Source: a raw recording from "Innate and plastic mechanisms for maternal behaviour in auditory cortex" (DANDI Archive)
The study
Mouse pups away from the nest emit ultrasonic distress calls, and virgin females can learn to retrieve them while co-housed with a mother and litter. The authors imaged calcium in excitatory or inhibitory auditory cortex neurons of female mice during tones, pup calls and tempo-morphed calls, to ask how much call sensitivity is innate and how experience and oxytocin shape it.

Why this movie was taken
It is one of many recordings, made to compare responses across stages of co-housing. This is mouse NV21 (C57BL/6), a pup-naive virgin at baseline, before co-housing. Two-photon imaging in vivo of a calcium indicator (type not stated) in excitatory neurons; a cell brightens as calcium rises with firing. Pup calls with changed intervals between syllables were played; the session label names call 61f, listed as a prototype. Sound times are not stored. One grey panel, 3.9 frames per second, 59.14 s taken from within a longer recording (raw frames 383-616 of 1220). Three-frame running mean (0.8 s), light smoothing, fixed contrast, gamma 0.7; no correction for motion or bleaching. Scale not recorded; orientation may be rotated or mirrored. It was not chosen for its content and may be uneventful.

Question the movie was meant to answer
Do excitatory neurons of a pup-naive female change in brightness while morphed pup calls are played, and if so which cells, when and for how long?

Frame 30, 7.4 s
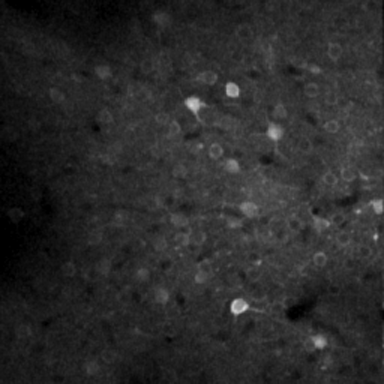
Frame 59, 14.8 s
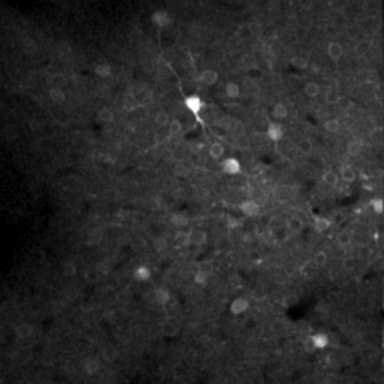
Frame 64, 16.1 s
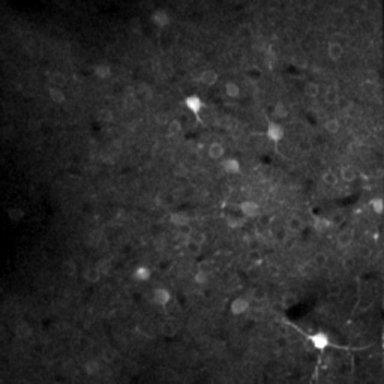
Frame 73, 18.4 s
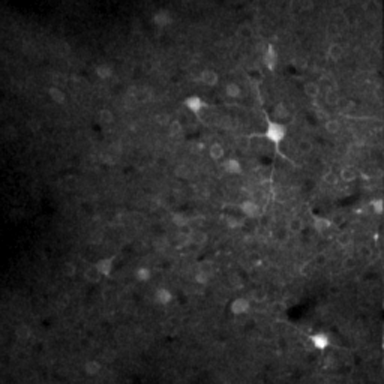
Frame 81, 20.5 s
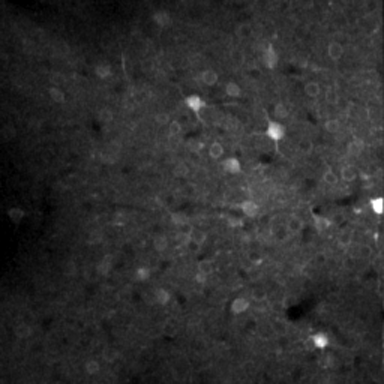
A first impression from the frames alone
The recurring ensemble may come in two alternating versions with different partners. Frames and notes: the core fires near 2.6, 16.6, 39 and 49.7 s. The ring beside the large vessel is bright near the first (3.3 s) and third (38.4-38.9 s) events but at rest in the second and fourth. The spindle-shaped upslope cell lights strongly at both poles in the second (16.9 s) and fourth (49.4 s) but not comparably in the first and third. Inference: one core may be recruited in two variants, as could happen if different calls, morphs or internal states share part of an ensemble. Four events are few, alternation can arise by chance, and at 2.6-3.3 s the vessel ring trails the core by several frames.

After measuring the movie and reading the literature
Steady core cells fire with changing partners
In a mouse that had never met pups, two spots in auditory cortex brightened together four times in a minute while other cells joined irregularly, and one of the four events held both supposedly exclusive partners, so two alternating versions of the group are not supported.

The decisive tests, all core events in the full recording and their alignment to sounds, cannot be run here: the clip holds 234 of 1,220 raw frames and sound times are not stored. What can be tested goes against two alternating versions.

A small group in this pup-naive female's auditory cortex does brighten together. A ring-shaped cell and a short branched process rise within a frame of each other in 4 of 4 events, near 2.3, 16.4, 38.7 and 49 s. A filled neighbour joins clearly in 3 of 4 and also fires alone. Whether ring and process are separate neurons is untested. The image is stable to about a pixel.

The partners only half fit. The ring beside the vessel rises in events 1 and 3 and not in 2 and 4, as reported. The spindle cell is strong in 2 and 4, but it also brightens in event 3, at about a quarter of that size. Its lower pole exceeds all 114 off-cell control spots; its upper pole exceeds 99% of them, on a baseline that was already climbing. So 1 of 4 events holds both partners. Two of the vessel cell's four responses, the largest, occur without the core, and its timing fits chance (P = 0.12-0.30). The spindle's two large responses do follow the core here (P = 0.017).

If the group had two versions, more cells should split the same way. Of 73 active regions, one followed events 1 and 3 and none followed 2 and 4. After merging likely pieces of one cell, only one group alternated at each of four detector settings, no more than shuffling gives (P = 0.71-0.92), and at stricter settings that one example changes sides. Nor were the events unusually crowded: mostly no more cells joined than at other busy moments. Coincidence with a steady core is seen; recruitment by it is not shown.

The sister baseline recording shows the same plane and one core event, with the vessel cell and without the spindle, which favours the proposal. Later there the spindle fires once and the vessel cell twice without the core. Over five events in two movies the negative relation is not significant (P = 0.09-0.18), before allowing for the cells being picked afterwards.

Averaging three frames blurs onset order but cannot produce these whole-cell differences; a short excerpt can easily produce apparent alternation. Stable cores with changing members are described in visual cortex (PMC8376248), and varying auditory ensembles across repeats in PMC12685297. What remains new is only this instance in one mouse. The source paper's full text could not be opened.

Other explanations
1. Two real alternating variants: about 6%. For: no strong-spindle event has the vessel ring, over 5 events in 2 movies (r = -0.60/-0.55, P = 0.09/0.13; rank P 0.175). Against: event 3 has both; no excess of cells following either class; the pair was picked after viewing.
2. Chance overlap of partners that also fire on their own: about 60% as the reason for the apparent alternation, compatible with the main explanation. For: vessel-ring timing fits chance; both fire without the core in the sister movie. Against: the spindle's two large onsets follow the core in this clip (P = 0.017 at +/-2 frames).
3. Different calls, morphs or internal states drive different partners: 10-15%; sound times and behaviour are not stored. My periodicity test used a null that ignores shared activity and shows nothing about sound locking.
4. Motion, focus or neuropil artefact: below 3% for core, vessel ring and strong spindle events; about 15% for the weak event 3 spindle rise, given its climbing baseline.
5. Processing: the three-frame mean and 3.9 Hz blur onsets by about a frame, so sub-frame order cannot be read. It cannot create or remove whole responses in chosen cells. The 59 s excerpt (234 of 1220 raw frames) can make four events look alternating. One optical plane hides other members.

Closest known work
Nearest: PMC8376248 (opened at passages): mouse visual cortex ensembles keep stable 'core' neurons while others are lost or join, with under 20% of neurons shared between stable ensembles. Same: steady core, changing members. Differs: visual cortex, days to weeks, statistical detection, no exclusive pair.
PMC12685297 (opened at passages): states that repeats of one sound activate differing ensembles in auditory cortex. Same tissue and method; differs in tones, holography, known sound times.
PMC4697675 (opened): auditory populations fall into few discrete states, the best precedent for discrete variants; a modelling abstract without a shared core with exclusive partners.
PMC5830453, PMC13321355 (abstracts only): pup-call coding and maternal experience.
Left as new: only this instance, in one pup-naive mouse; two exclusive partner sets would be new, but the data do not show them.

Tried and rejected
Two-class split of whole-image maps: no grouping, values not above unrelated times. Region patterns: no excess of alternating patterns at four settings; label of the one example threshold-dependent. Five-event exclusion test: P 0.09-0.18, uncorrected for picking cells afterwards. Event size against other times: mostly not exceptional, so 'recruitment' wording dropped. Periodicity: unsuitable null. Cell matching to rec_15980754: failed. Not runnable here: all core events in the 1220-frame recording, and alignment to stimuli.

